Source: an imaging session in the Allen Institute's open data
# Fast motion quiets most interneurons of visual cortex, and slow motion leaves them ringing

One might expect inhibition in visual cortex to grow with the strength of the picture. In the upper layers of this mouse's primary visual cortex, most inhibitory neurons did the opposite. About six in ten were more active in front of a blank grey screen than during any block of stimuli. Bold stripes pushed them down, and bold stripes moving fast suppressed three quarters of the population. One cell in ten, nearly always a deeper one, went the other way and preferred fast motion.

Slow, bold stripes had a further effect, which appeared when they vanished. On nearly half of such trials the interneurons dipped together and then pulsed at about 4.5 Hz. After this ringing, the cells best driven by the stripes began their next response a third to a half weaker.

## The cells and the experiment

Cortical interneurons fall into a few families, known from other work. Parvalbumin (PV) cells inhibit the bodies of excitatory neurons, and somatostatin (SST) cells inhibit their dendrites. VIP cells mainly inhibit SST cells, which inhibit them in return. Lamp5 and Sncg cells are concentrated near the surface. Here all the families could carry the calcium indicator jGCaMP8s. They were seen together but could not be told apart, so every family name given to a recorded cell below is a guess.

The recording holds 470 clearly active cell bodies in eight planes, from 40 to 320 µm deep, under one patch of cortex 400 µm wide. This spans roughly layers 1 to 3. The mouse, a 20-week-old female, watched passively for an hour with no task. She stood on a wheel and sometimes shuffled, but never ran.

She saw 1,094 drifting gratings in eight directions, each lasting 2 s and followed by 1 s of grey. In contrast blocks the stripes drifted at 1 Hz and their contrast varied from 5% to 80%. In speed blocks contrast stayed at 80% and the drift varied from 1 to 15 Hz, or 25 to 375 degrees per second. Each block ran twice, with six minutes of grey at half time. The logged stimulus times were 20 s early and were shifted. The order of contrasts, speeds and directions had to be inferred, so absolute directions are uncertain.

Activity is given in points, meaning percent change in fluorescence relative to a cell's baseline (% ΔF/F). A response is the change from just before a grating to its last 1.5 s, unless stated otherwise. Cells counted as excited, suppressed or having a preference passed a test with a 5% false discovery rate.

## Most interneurons prefer faint stripes

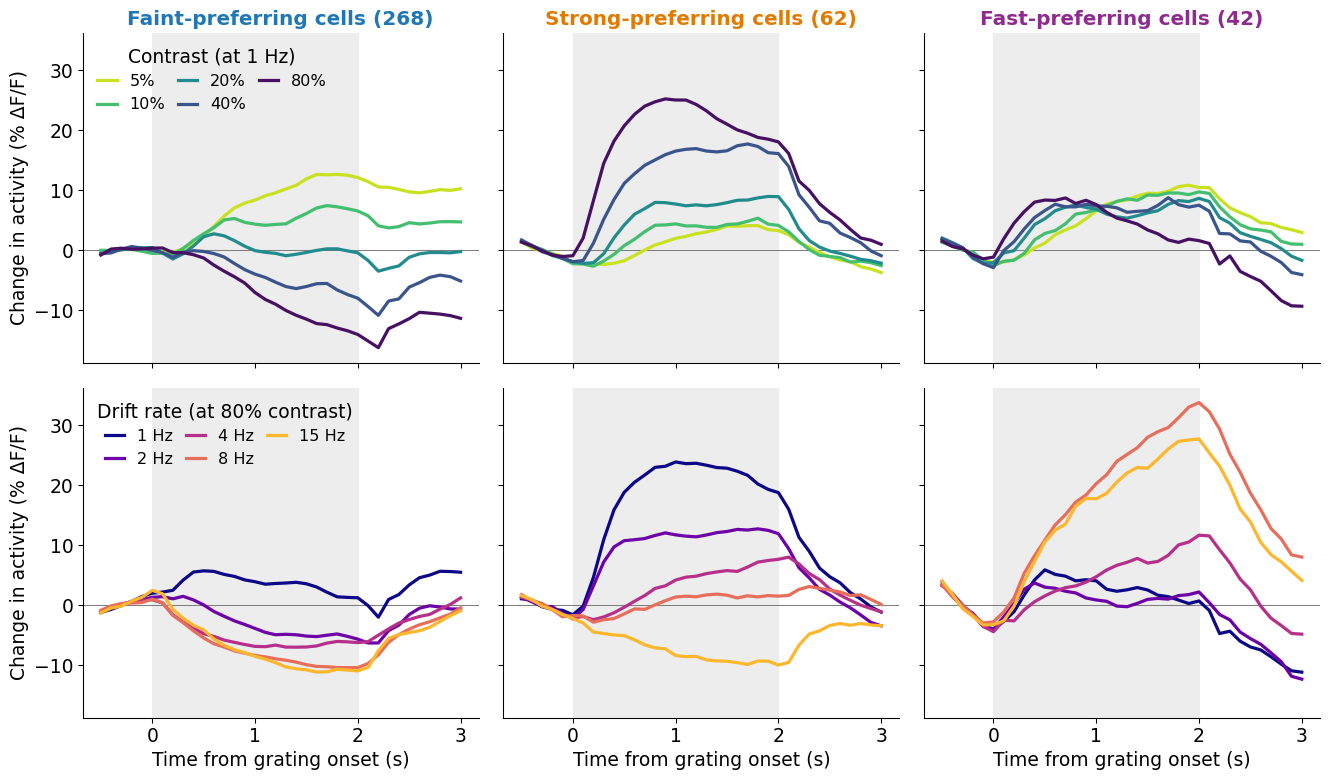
The figure shows three groups of cells, picked in the first half hour and plotted from the second. Shading marks the grating. Over the whole hour the groups held 302 faint-preferring, 70 strong-preferring and 46 fast-preferring cells, leaving 52 unassigned. They are regions of a continuum, without clean gaps between them.

In all, 325 cells (69%) responded more to contrasts of 5–10% than to 40–80%, and only 85 (18%) did the reverse. Both counts include some fast-preferring cells. The faint-preferring group rose by 8.7 points at 5% contrast and fell by 8.3 points at 80%, changing sign between 20% and 40%. The preference was dependable: of 287 cells that showed it in the first half hour, 283 leaned the same way in the second. It remained the majority's preference when the mouse was still. It held in 314 cells after subtracting all of the surrounding glow from axons and dendrites, the neuropil.

Faint stripes deserve only part of the credit for the rise. On 14 trials with no grating at all, the same cells rose by 4.6 points as they recovered from earlier suppression. The extra effect of a 5% grating was modest and only just significant. Suppression by strong contrast is the firmer result.

The strong-preferring cells moved first. At 80% contrast they reached half their peak in 0.25 s, peaked at 0.85 s and sagged by a quarter before the grating ended. The majority took about 1 s to complete half of their fall, although the slow clearance of calcium exaggerates this lag.

Millman and colleagues (2020, eLife) found that VIP cells favour low contrast and are often suppressed by high contrast, while SST cells favour high contrast. Bugeon and colleagues (2022, Nature) found Sncg cells uniformly suppressed by visual stimuli, but the other families mostly excited. A plausible mechanism is that strong stripes recruit SST cells, which then hold down other families. Yet the majority here is probably too large to be VIP cells alone. At low contrast, seven of the eight directions raised it by 7 to 11 points, recovery included. VIP cells narrowly prefer front-to-back motion, but Millman found that response weak in still mice, so this breadth says little about identity.

## Fast motion quiets both groups

If two groups simply inhibited each other, quieting one should release the other. Fast motion brought both down. In the speed blocks, a 15 Hz grating suppressed 75% of all cells and excited only 11%. At 1 Hz, with the same contrast, 59% rose and 16% fell. Much of that rise was recovery from the previous grating, since the population gained about 6 points whether the 1 Hz grating was shown or left out.

The strong-preferring cells turned out to be specialists for slow motion. Their response fell steadily from +23 points at 1 Hz to −8 points at 15 Hz, where 49 of the 70 were suppressed. The faint-preferring cells gained nothing from this. Compared with blank trials they were held down at every speed, by about 9 points at 1 Hz and 20 at 15 Hz.

The fast stripes were not merely too quick to see. On the 11 blank trials in the speed blocks the population rose by 6.2 points, whereas a 15 Hz grating lowered it by 5.7. About 0.1 s after a fast grating ended, activity began to climb back. For the strong-preferring cells the case is weaker, since they also sank by about 4 points on blank trials.

Something other than the slow-driven cells therefore seems to hold the majority down during fast motion. One candidate is a separate set of inhibitory cells. Another is a loss of the local excitation that interneurons share. Excitatory cells were not recorded, so that possibility remains open.

## A deeper minority answers to speed

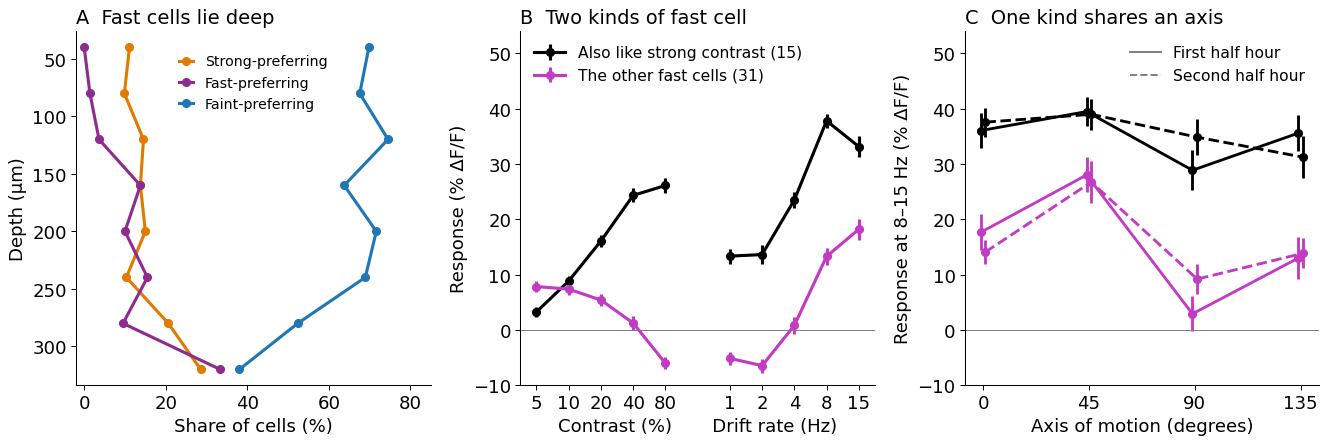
Forty-six cells were excited at 8–15 Hz and preferred those rates to 1–2 Hz. Only 3 of the 189 cells at 120 µm or shallower did so, against 43 of 281 at 160 µm or deeper. At 320 µm they made up a third of the cells. Of 42 picked from the first half hour alone, 39 behaved the same way in the second. Their signal was their own: nine in ten brightened even with no neuropil subtracted, while the neuropil dimmed. Their fluorescence kept climbing until the grating ended, mostly because calcium accumulated: their estimated firing levelled off within about half a second.

Contrast divided them in two. Fifteen also preferred strong contrast, responded at every speed and peaked at 38 points at 8 Hz. They cared little about the axis of motion. Such broad responses would suit PV or SST cells that pool many inputs.

The other 31 were stranger. In the contrast blocks they resembled the majority, rising with faint stripes and falling by 6 points at 80% contrast. Yet that same contrast raised them by 18 points when it drifted at 15 Hz. A test with slow gratings alone would have classed many of them as suppressed by contrast. As a group they also favoured one oblique axis of motion, giving about 28 points along it and 6 along the worst. The pattern appeared in both half hours (p < 0.001 in each).

Their depth and favoured axis suggest a common input that carries fast motion, perhaps from layer 4 or the thalamus. That is a guess, and a quirk of how the monitor draws fast stripes could also favour one axis. It is tempting to name the fast cells as the source of the general suppression, but the evidence does not support it. Across repeats of the same fast grating in the still mouse, larger responses in these cells went with less suppression of the majority (r about +0.25). Shared arousal could be hiding an inhibitory link.

## The network rings when a slow, strong grating ends

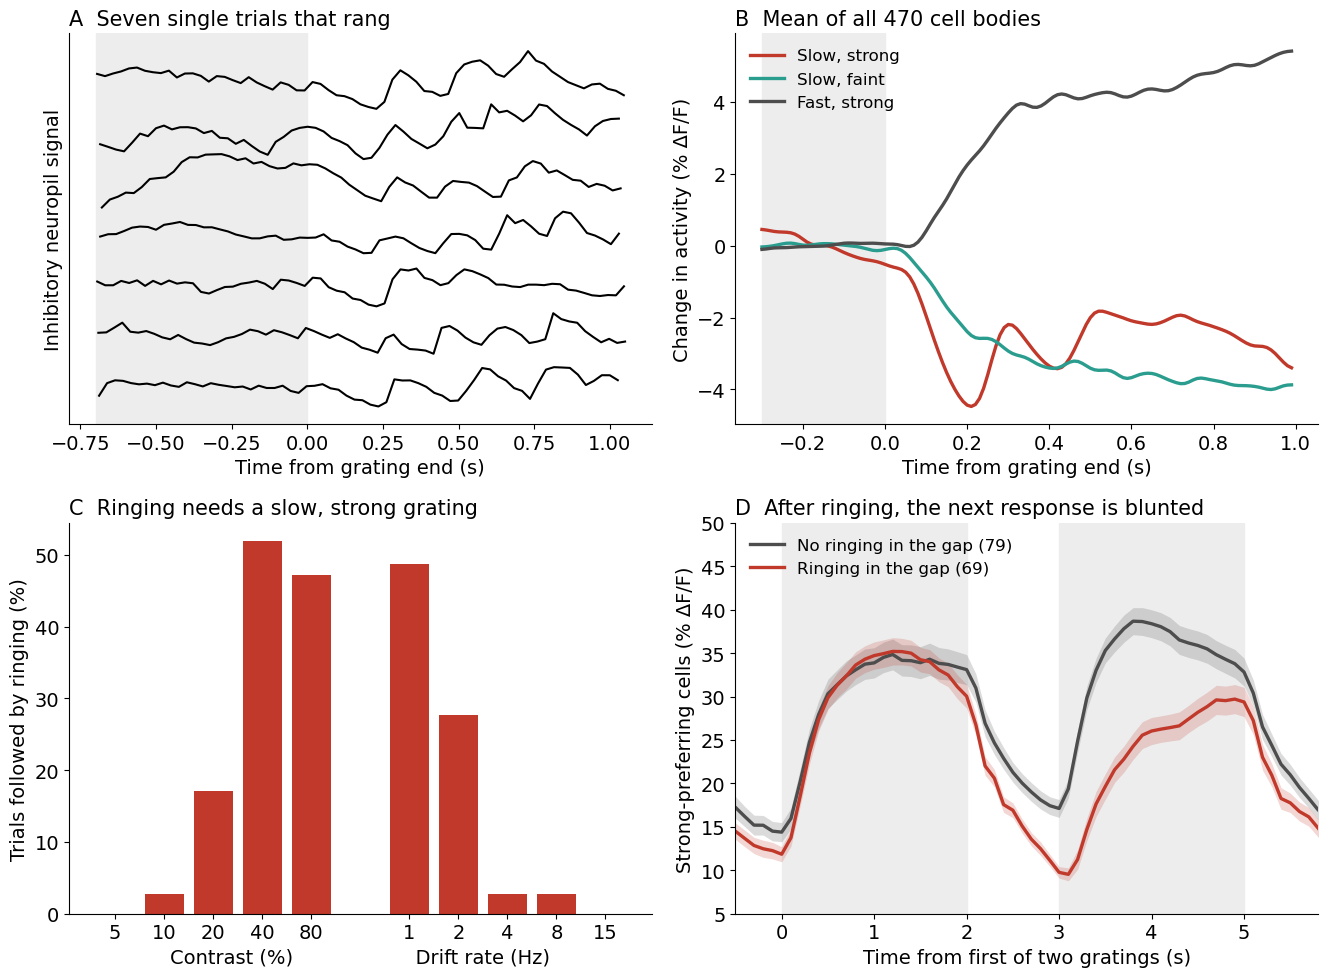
When a slow, strong grating disappeared, the interneurons fell together to a trough 0.21 s later. They rebounded at 0.30 s, fell again at 0.42 s, and showed further peaks at 0.52 and 0.72 s. The planes were scanned in turn, so together they sampled the shared neuropil 38 times a second, enough to show the rhythm on single trials. Its median frequency was about 4.5 Hz, and half of the episodes lay between 4.2 and 4.8 Hz.

A trial counts as ringing here if the rhythm was stronger than it was during 99% of the long grey period. This happened after 191 of 434 slow, strong gratings (44%), meaning 1–2 Hz at 40–80% contrast. It followed only 3 of 219 faint gratings and 3 of 222 fast ones. Speed mattered sharply. At equal contrast, ringing followed 49% of 1 Hz gratings, 28% of 2 Hz gratings and 3% of 4 Hz gratings, even though 4 Hz is closest to the rhythm's own frequency.

The rhythm reached every depth. In all, 344 cells (73%) pulsed in step with it and only two pulsed against it. With the neuropil fully subtracted, 215 (46%) were still in step: about six in ten faint-preferring cells, but only two in ten strong-preferring ones. Body movement is an unlikely source, since ringing followed 49% of suitable gratings when the mouse was still and 20% when she was shuffling.

Other work describes a 3–5 Hz rhythm in the visual cortex of awake mice and ties it to the loop between cortex and thalamus (Nestvogel and McCormick, 2022, Neuron). Familiar stimuli evoke a similar rhythm (Gao and colleagues, 2021, Journal of Neuroscience). The ringing is probably the same phenomenon. A plausible trigger is the sudden loss of sustained drive, which would let thalamic cells hyperpolarise and fire rebound bursts. That would explain why the ringing starts with a dip, and why it follows the gratings that best drive the strong-preferring cells. The thalamus was not observed here.

## After ringing, the next response is blunted

Because only some trials rang, similar stimuli can be compared with and without the rhythm. On 148 occasions one slow, strong grating followed another. The strong-preferring cells answered the first grating about equally whether or not ringing was to follow. Their early response to the second, measured 0.3 to 0.9 s after onset, was 16.6 points after a quiet gap and 7.1 points after a ringing one (panel D above).

Part of that difference goes with movement, which lifts these cells and was about four times commoner in the pairs without ringing. A deficit of about 5 ± 2 points remained after allowing for movement, contrast, speed and the size of the previous response. A deficit was also present in the still mouse, and was clear in the second half hour but uncertain in the first. By the end of the second grating it had largely gone.

Much of what looks like adaptation from one trial to the next therefore goes with this network event. In the contrast blocks, the early response to a strong grating was 19 points after a faint one. It was 16 points after a strong one that did not ring, and 8 points after one that did. Repeating the same orientation cost a further 2 ± 2 points, too uncertain to show or exclude fatigue of orientation-specific inputs.

Einstein and colleagues (2017, Journal of Neuroscience) reported that 3–5 Hz oscillations reduce the responsiveness of visual cortical neurons. The interneurons here were themselves less active after ringing, which hints at a withdrawal of excitation rather than a surge of local inhibition. The link is a correlation, and a brief lapse in alertness could produce both the ringing and the weak response.

## The majority carries a lingering trace of contrast

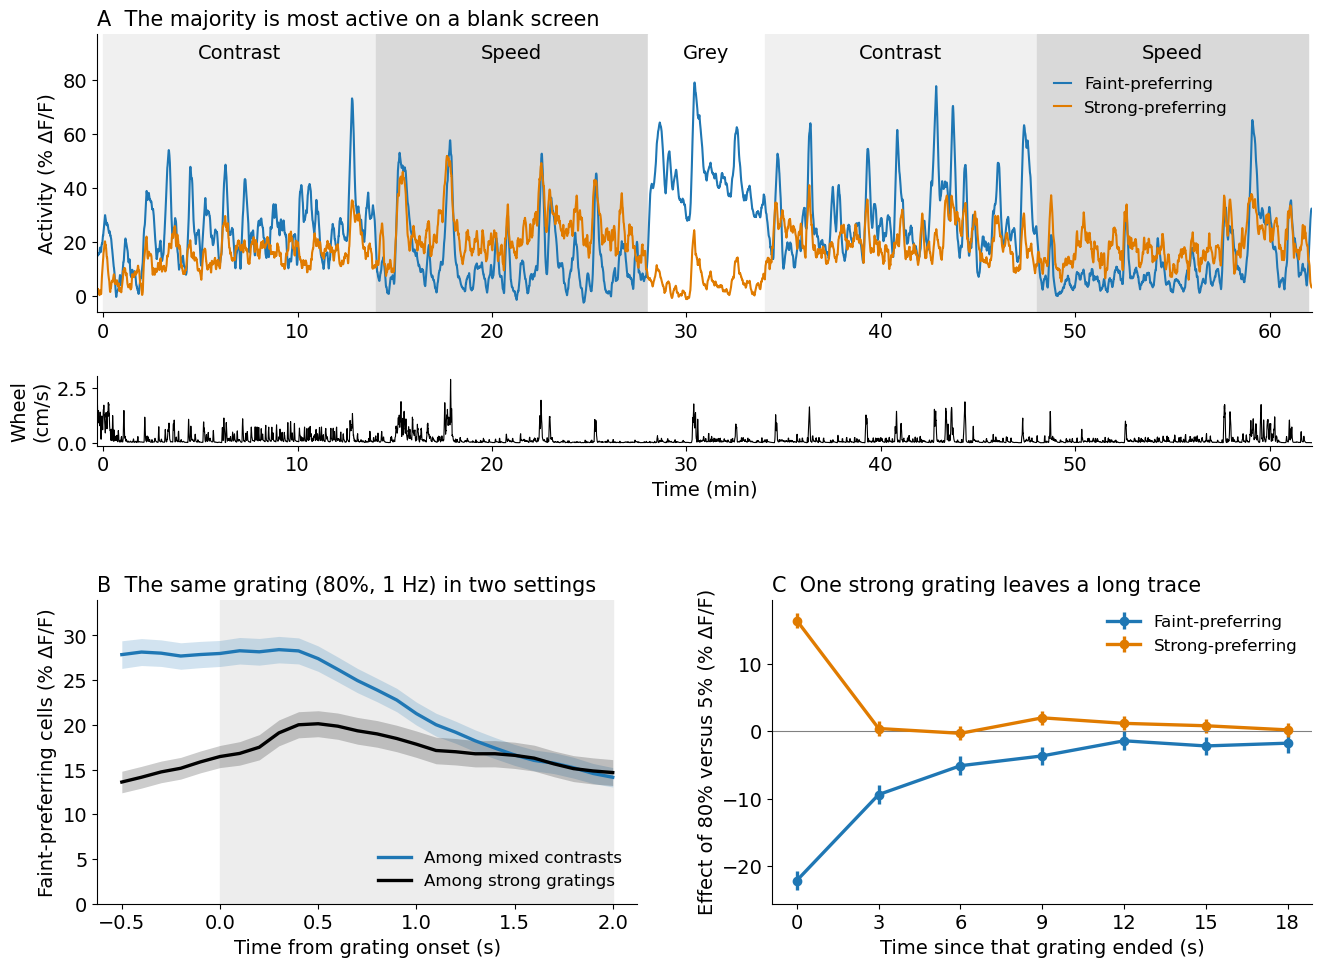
With the mouse still, the faint-preferring cells averaged 41 points during the long grey period. They averaged 13 and 22 points in the two contrast blocks, and only 6 to 8 in the speed blocks, where every grating was strong. Raw fluorescence faded over the hour, so these levels are approximate, but even in the raw signal grey exceeded both neighbouring blocks in more than half of all cells. The strong-preferring cells were at their quietest on grey.

One second of grey was far too short for the majority to recover. Compared with a 5% grating, a single 80% grating left them 22 points lower at its end. They were still 9 points lower 3 s later, 5 points lower at 6 s and 4 points lower at 9 s. The strong-preferring cells showed no such trace at 3 s. The majority's estimated firing during a faint grating was about a fifth lower if the previous grating had been strong. It showed no clear trace beyond that, so the long tail may be slow calcium clearance.

This carry-over can reverse the apparent sign of a response. The 80%, 1 Hz grating appeared in both kinds of block. It lowered 247 cells in the contrast blocks but only 77 in the speed blocks. Eighty-five cells switched from falling to rising, and none switched the other way. The main reason was the starting level. The faint-preferring cells began at 28 points in one setting and 15 in the other, and ended at 15 in both. Measured against blank trials, the grating suppressed them in both settings. Their estimated firing during the grating was higher in the speed blocks, so sensitivity may have changed too. One guess is that these cells have a steady background drive from which strong stimulation is subtracted.

Over the hour, by comparison, responses barely adapted. Fast gratings lowered the majority by 8.7 points in the first speed block and 8.8 in the second. Strong gratings raised the strong-preferring cells by 17 and 18 points in the two contrast blocks. Ringing became somewhat rarer, falling from 50% to 38% of suitable trials.

## A shuffle of the feet lifts nearly every cell

Vision divided the interneurons, but movement united them. In 28 isolated bouts the mouse rocked the wheel for about 4 s without going anywhere. These bouts raised 443 cells (94%) and lowered two. The mean rise over the first 5 s was 25 points, more than three times the population's best average response to any contrast or speed. It had faded to half only about 13 s after the bout began, outlasting most of the movement. It included 98% of faint-preferring and 80% of strong-preferring cells.

So long-lasting a rise points to arousal, perhaps carried by acetylcholine or noradrenaline, more than to shaking of the tissue. No pupil record was available to check this. The mouse moved about equally during faint and strong gratings, and during slow and fast ones, so movement does not explain the visual preferences. Nor was there a sign that aroused VIP-like cells shut down the strong-preferring ones, as a simple disinhibition scheme would predict.

## What this suggests about the circuit

In this one resting mouse, the set of active interneurons changed with the scene. A large population, about seven in ten cells down to 240 µm, was active when there was little to see. A smaller set took over for bold, slow patterns, and a deeper set for fast ones. Counting cells does not measure the inhibition that excitatory neurons receive, because a few PV cells may outweigh many others and calcium imaging reports their firing poorly. If much of the majority inhibits other interneurons, its slow rise in featureless scenes could raise the cortex's sensitivity to weak signals. Testing that idea would need the cells' molecular identities and a recording of their excitatory neighbours.

